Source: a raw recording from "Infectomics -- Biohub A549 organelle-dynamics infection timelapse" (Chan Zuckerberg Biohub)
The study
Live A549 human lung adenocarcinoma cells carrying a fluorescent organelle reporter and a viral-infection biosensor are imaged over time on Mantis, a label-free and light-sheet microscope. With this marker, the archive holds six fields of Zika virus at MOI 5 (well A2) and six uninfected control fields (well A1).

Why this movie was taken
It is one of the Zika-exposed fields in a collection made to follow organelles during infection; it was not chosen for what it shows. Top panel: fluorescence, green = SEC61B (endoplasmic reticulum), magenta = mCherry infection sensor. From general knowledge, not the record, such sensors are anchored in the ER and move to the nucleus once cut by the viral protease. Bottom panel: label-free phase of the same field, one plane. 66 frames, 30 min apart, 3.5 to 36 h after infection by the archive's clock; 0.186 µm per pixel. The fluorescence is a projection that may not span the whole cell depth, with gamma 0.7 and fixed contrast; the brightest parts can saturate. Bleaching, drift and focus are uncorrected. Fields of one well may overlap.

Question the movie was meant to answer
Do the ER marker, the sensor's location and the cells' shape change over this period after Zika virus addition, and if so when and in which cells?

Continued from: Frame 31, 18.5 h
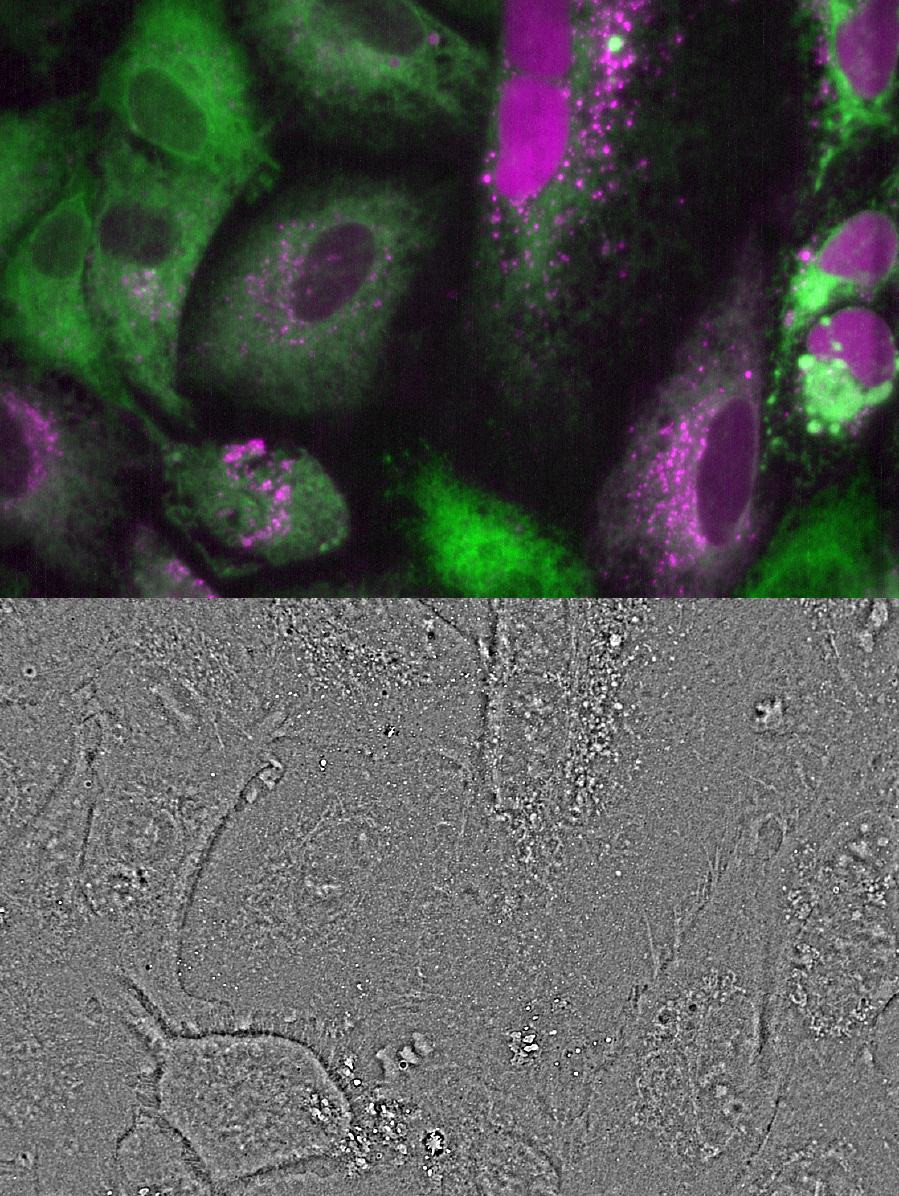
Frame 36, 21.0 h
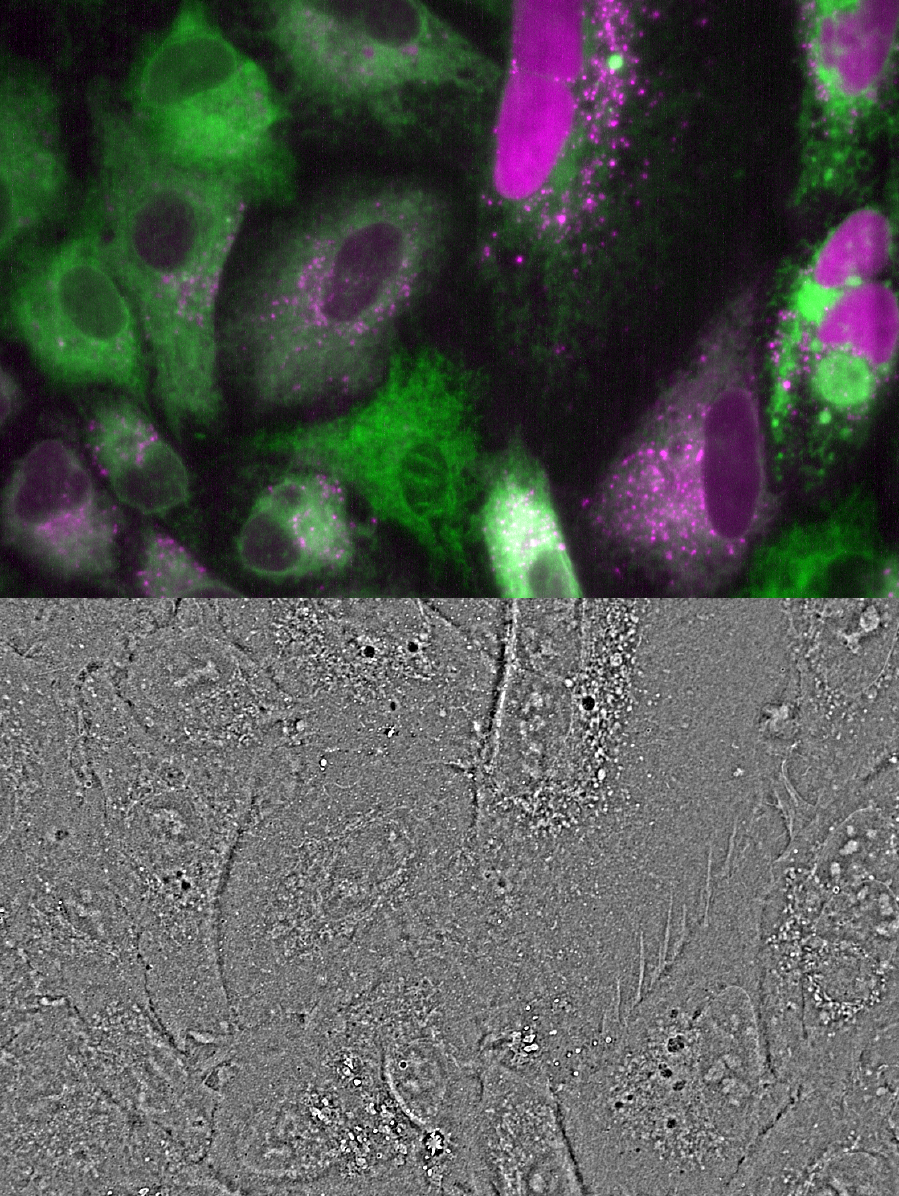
The small lower-left A549 cell completes mitosis, so its abrupt rounding was division rather than injury. By 19.0 h two rounded daughters share the mCherry-filled vesicles; by 19.5 h ER outlines re-formed, mCherry-poor nuclei, and the daughters then respread. A cell beyond them at the field's edge probably divides too: at 20.0 h it is rounded, with no nuclear outline and clustered vesicles, and by 20.5 h a dim nucleus has re-formed. With the earlier upper-left division, this shows that some cells in the exposed well still cycle without strong sensor release.

The right-hand sensor-positive pair diverges further. Nuclear mCherry strengthens in both nuclei, while the lower one's lumpy SEC61B mass consolidates by 19.5 h into one smooth, roughly spherical body with a bright rim, matched by a round structure in phase by 21.0 h. Its persistence favours stable membrane reorganisation; viral replication membranes or stacked ER from SEC61B overexpression could both do this. The nuclei now abut, but they arrived hours apart, so they belong to two cells pressed together.

The ER-rich cell spreads a normal network into the gap, and a cell bright in both markers enters beside it with a dim nucleus. The central nuclei stay very bright.

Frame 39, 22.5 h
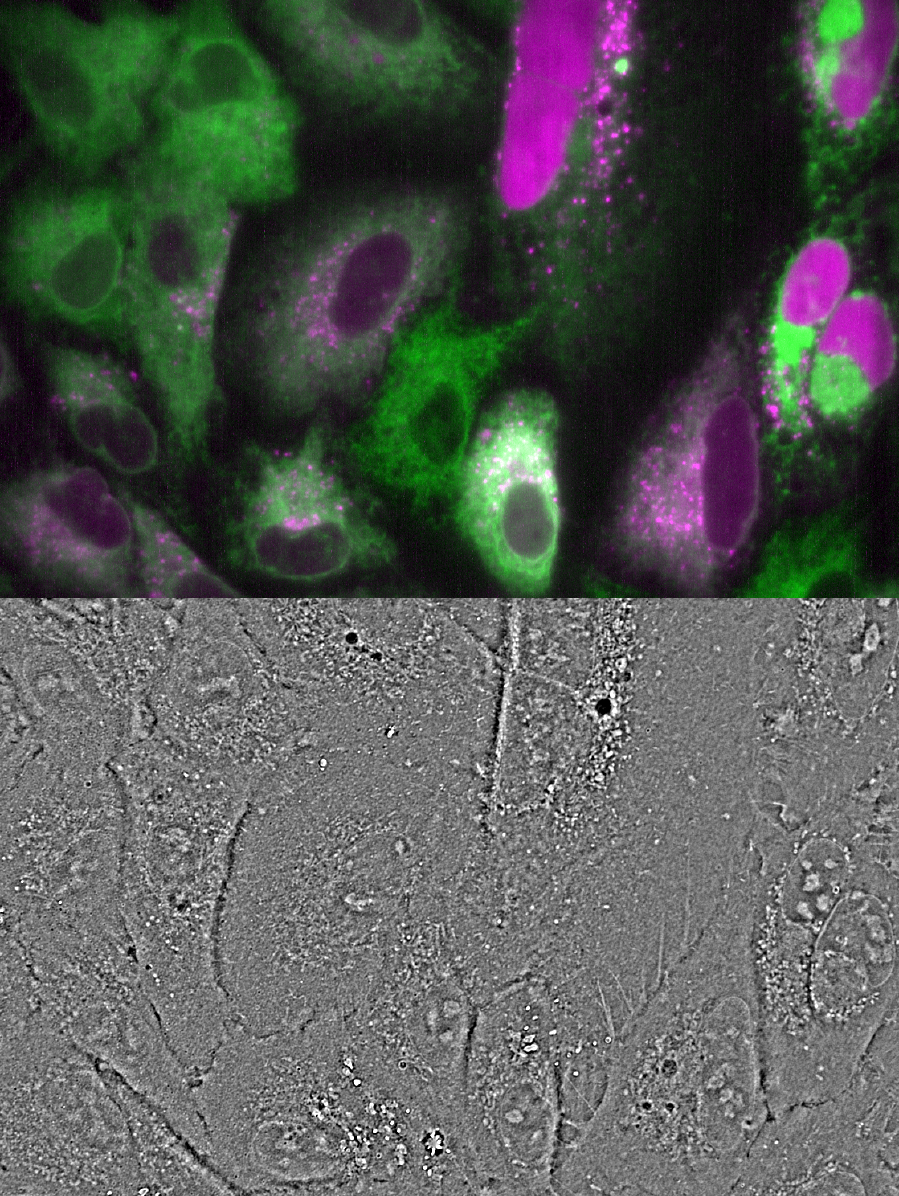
The sensor-positive A549 cells hold their state. In the right-hand pair both nuclei stay rich in mCherry, and the spherical SEC61B body, about 10 µm across, now sits in a deep hollow of the lower nucleus; in phase one smooth oval seems to enclose both. A stiff membrane body could be indenting the nucleus, though overlap in projection remains possible. The ER mass between the nuclei lengthens along their flank.

The upper-right cell, in view since about 18 h with moderate nuclear sensor, increasingly resembles them: by 22.5 h its nuclear mCherry is roughly half again its 21.0 h level, and a bright, rounded ER mass sits beside the nucleus. Part of this may be movement into view, but it makes coupled ER condensation and sensor release less likely to be one cell's quirk.

The newcomer bright in both markers is informative: its mCherry stays with the ER and puncta, leaving the nucleus dim, as uncleaved sensor should. The elongated neighbour is also unchanged.

In the central cell, the two-marker spot still matches a small refractile body in phase, as at 9.5 h. The larger dark body beside it is a separate structure, probably a lipid droplet or vacuole.

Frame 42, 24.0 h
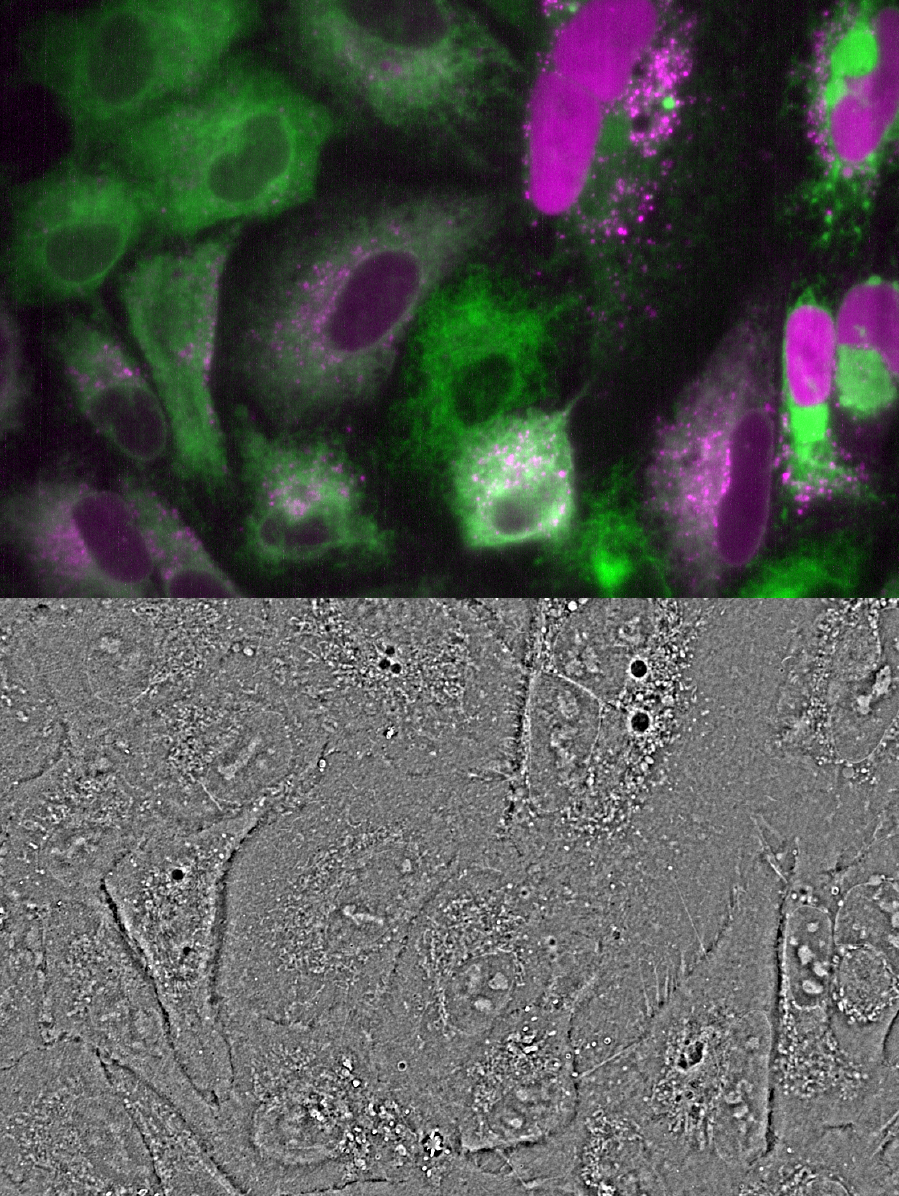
The right-hand sensor-positive A549 cells keep their condensed ER while moving and changing shape. By 24.0 h the upper nucleus of the pair and its SEC61B mass have stacked into a narrow, straight-sided column, with vesicles gathered below, while the spherical ER body stays against the other nucleus as the two cells draw apart behind a distinct border in phase. Durable ER masses fit tightly packed membrane, but neither marker can separate viral replication sites from SEC61B-driven stacking.

The central cell keeps very bright nuclei as it shifts sideways. Its phase-dark bodies separate into two, at least one matching a gap between the mCherry vesicles, so these are probably vacuoles or lipid droplets rather than ER aggregates.

The cell bright in both markers compacts into a block and trails a thin process, probably a retraction fibre. Its nucleus indents but stays mCherry-poor, so reshaping alone does not release the sensor. The wedge-shaped upper-left cell also contracts, and its nucleus becomes hard to see; mitotic entry is possible but unproven.

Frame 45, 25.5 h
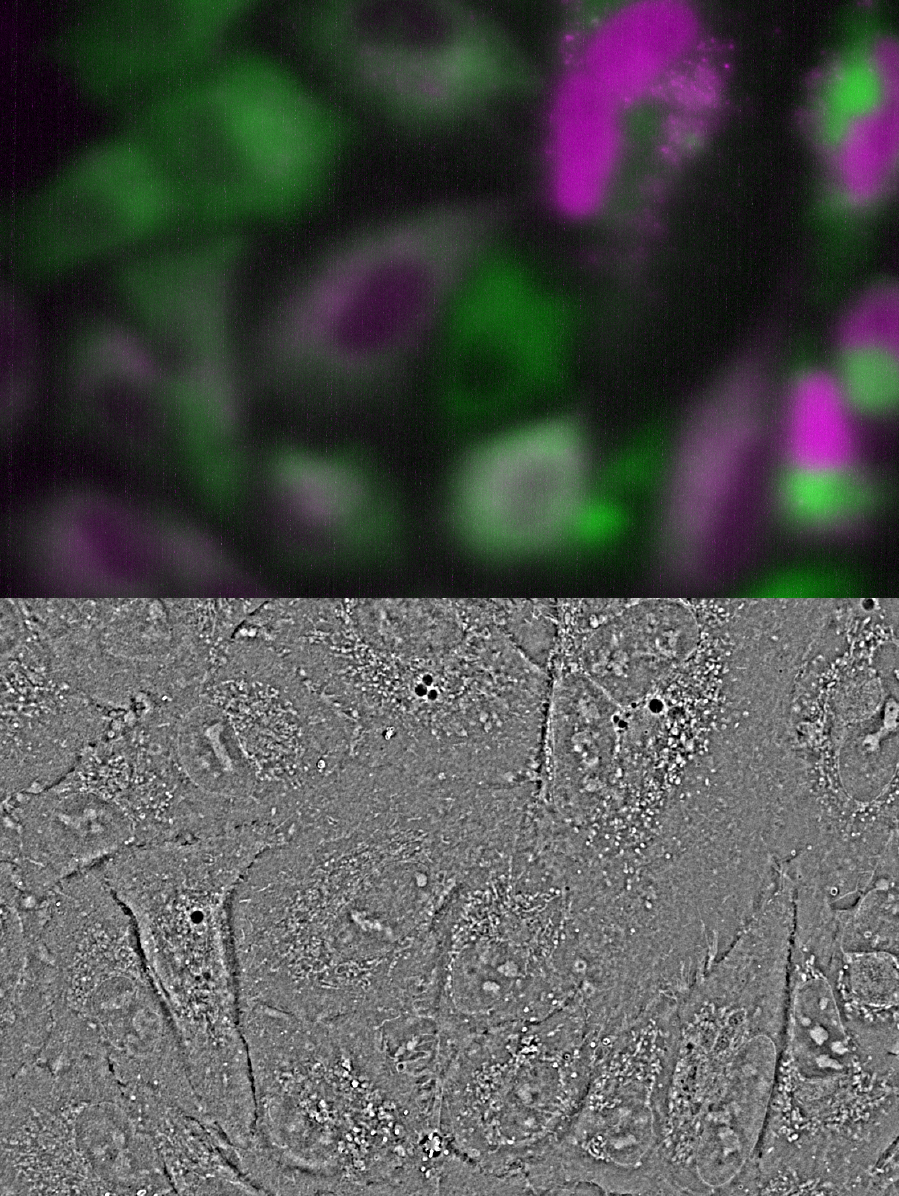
The sensor-positive A549 cells hold their state as they migrate, while a newly visible cell complicates the link between ER condensation and sensor release. Crawling in beside the cell bright in both markers, it shows by 25.0 h a compact SEC61B mass against a nucleus without detectable mCherry. Its cytoplasm also has little mCherry, so it may carry too little sensor to report protease, or its ER mass may come from SEC61B stacking without infection.

The column-shaped cell's nucleus and ER mass travel together by roughly 14 µm within the hour to 25.0 h, away from its neighbour. There the spherical ER body looks squarer in phase, so it is probably deformable rather than stiff, as I suggested at 22.5 h.

The cell bright in both markers retracts its process, and its nucleus loses the indentation but stays mCherry-poor. The wedge-shaped cell never rounds, so mitotic entry now looks unlikely. At 25.5 h defocused fluorescence, with phase still sharp, accounts for the apparent loss of ER mesh and puncta; it is not ER collapse.

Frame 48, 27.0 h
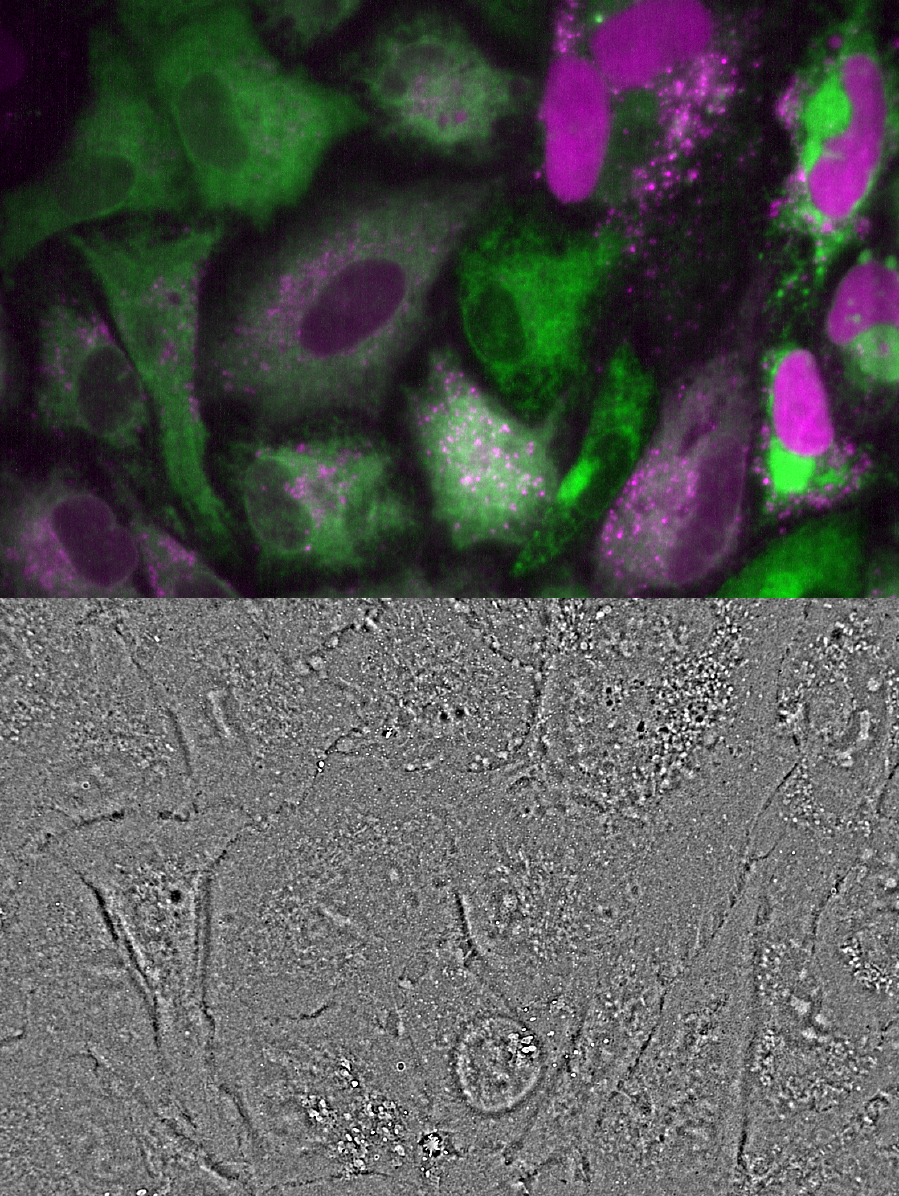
Most A549 cells keep an extended ER with mCherry-poor nuclei, and the mesh and puncta that return at 26.0 h confirm that the 25.5 h loss was defocus. Strong sensor release stays with the central cell and the right-hand cells: the column-shaped cell, its neighbour with the spherical ER body, and the upper-right cell above them. The upper-right cell's nucleus curves and notches around its SEC61B mass, and bright ER fragments trail into a thin extension below it, while its nuclear mCherry keeps rising.

One cell at the top edge, between the central cell and the upper-left group, divides. At 26.5 h it has a thick phase border fringed with retraction fibres, its nuclear envelope is gone, and ER and vesicles surround a dark chromosome zone; by 27.0 h two respreading sisters have ER-rimmed, mCherry-poor nuclei.

The slender mCherry-poor cell's ER mass draws out into a streaky bar as the cell narrows, which suggests pliable stacked membrane, still without detectable nuclear sensor. The cell bright in both markers contracts and re-extends; overlying vesicles and ER now hide its nucleus, so its sensor state is temporarily unreadable.

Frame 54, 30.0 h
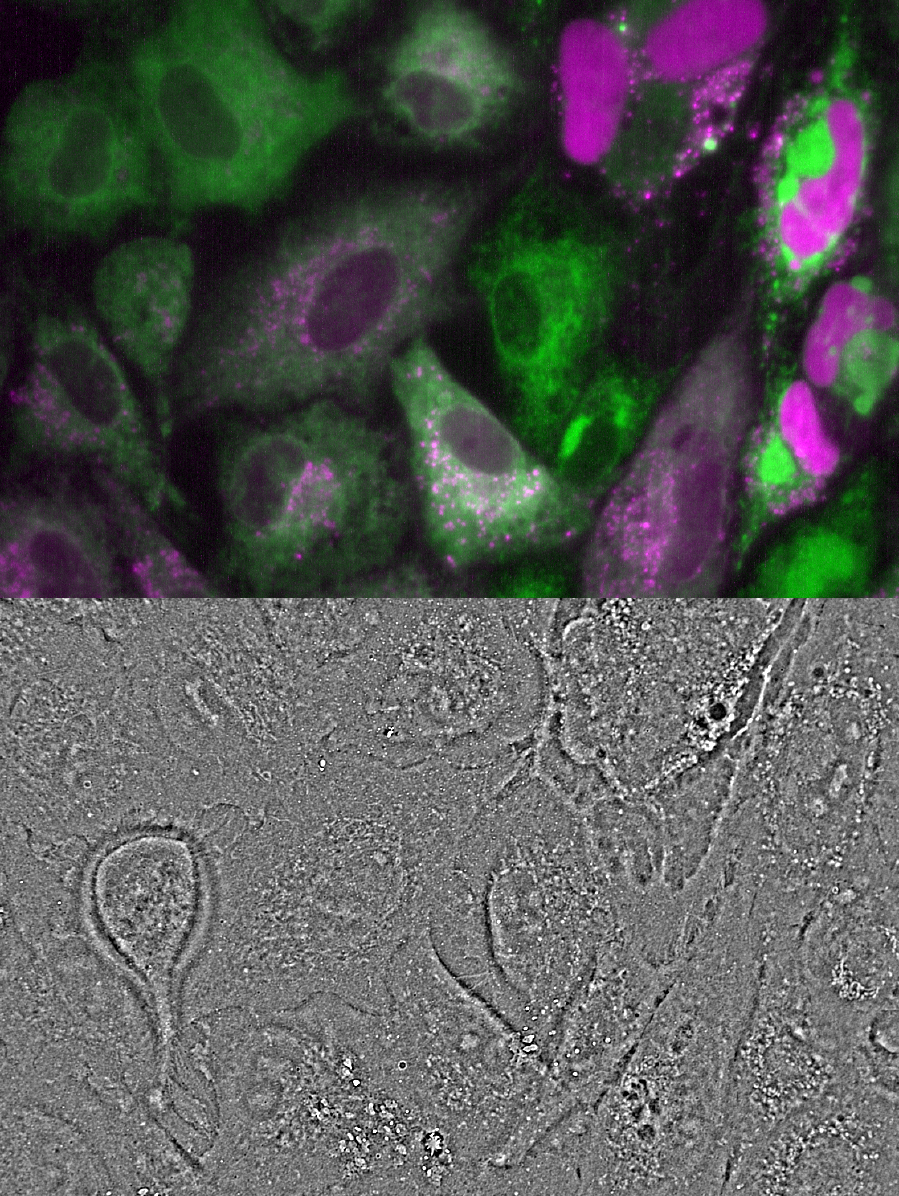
The sensor-positive central A549 cell is pulling in its margin. Its leading vesicles withdraw toward the nuclei, and from about 28.0 h the phase panel shows its lower edge thickening and becoming jagged, with fibres left behind, as expected when contractility outpaces adhesion. A phase-dark body beside the packed vesicles enlarges, probably a vacuole. This could be early cytopathic change, but migrating cells also retract, and its nuclei stay intact and mCherry-rich.

The wedge-shaped, mCherry-poor cell changes faster: it holds its shape through 29.5 h, then by 30.0 h contracts into a thick teardrop on a fibre-trailing tail. This reopens the mitotic entry I called unlikely at 25.5 h; abrupt detachment or injury would look similar.

The cell bright in both markers shows its nucleus again from 28.0 h, dimmer than its cytoplasm, so strong sensor release is still absent. The slender cell broadens yet keeps its ER bar and mCherry-poor nucleus. The upper-right and column-shaped cells keep condensed ER and gain still more nuclear mCherry, and the column-shaped cell's nucleus narrows late. Beside it, the once spherical ER body turns irregular and globules overlie a distorted, sensor-positive nucleus, perhaps early failure of that cell.

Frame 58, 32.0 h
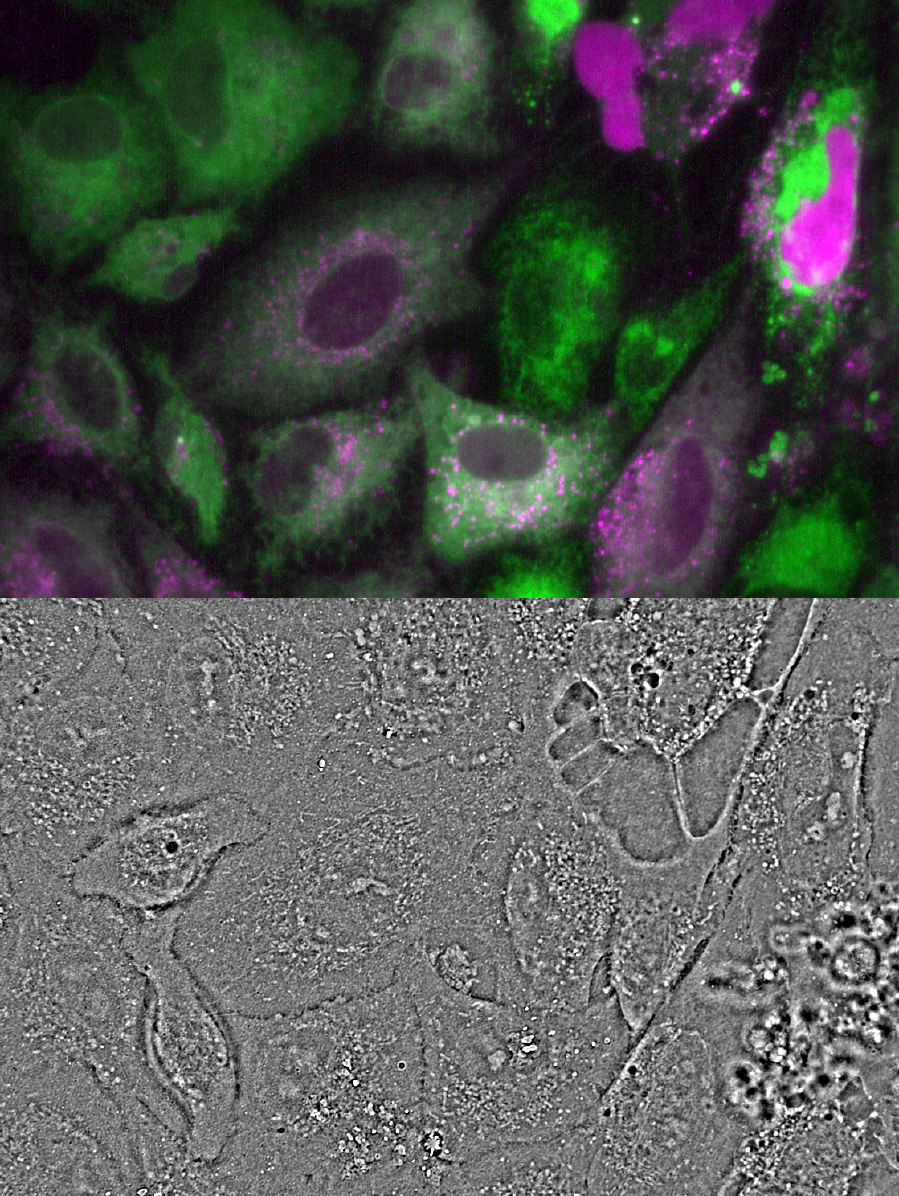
The column-shaped A549 cell and its neighbour with the spherical ER body, both sensor-positive, die in sequence, the first clear killing here. The neighbour loses nuclear mCherry as it shrinks and blebs at 31.0 h, then fragments by 31.5 h. The column-shaped cell still has an intact nucleus at 31.5 h, with more mCherry than at any earlier time, but by 32.0 h only SEC61B-bearing fragments and refractile blebs remain. Blebbing suggests apoptosis; sensor loss also suggests membrane rupture. Virus is a plausible trigger, but dying-cell signals or reporter stress could contribute.

The central cell survives but retracts, leaving thin membrane spans between tethers, and one mCherry-rich nucleus pinches into a dumbbell by 32.0 h, probably under contractile or neighbour pressure. The upper-right cell also persists with an equally bright nucleus, so the strength of sensor release does not fix the time of death.

The wedge-shaped cell was entering mitosis after all: two daughters at 30.5 h respread without strong nuclear mCherry. The slender cell's ER bar breaks into patches and largely disperses by 32.0 h, beyond the slight defocus, so that condensation appears reversible.

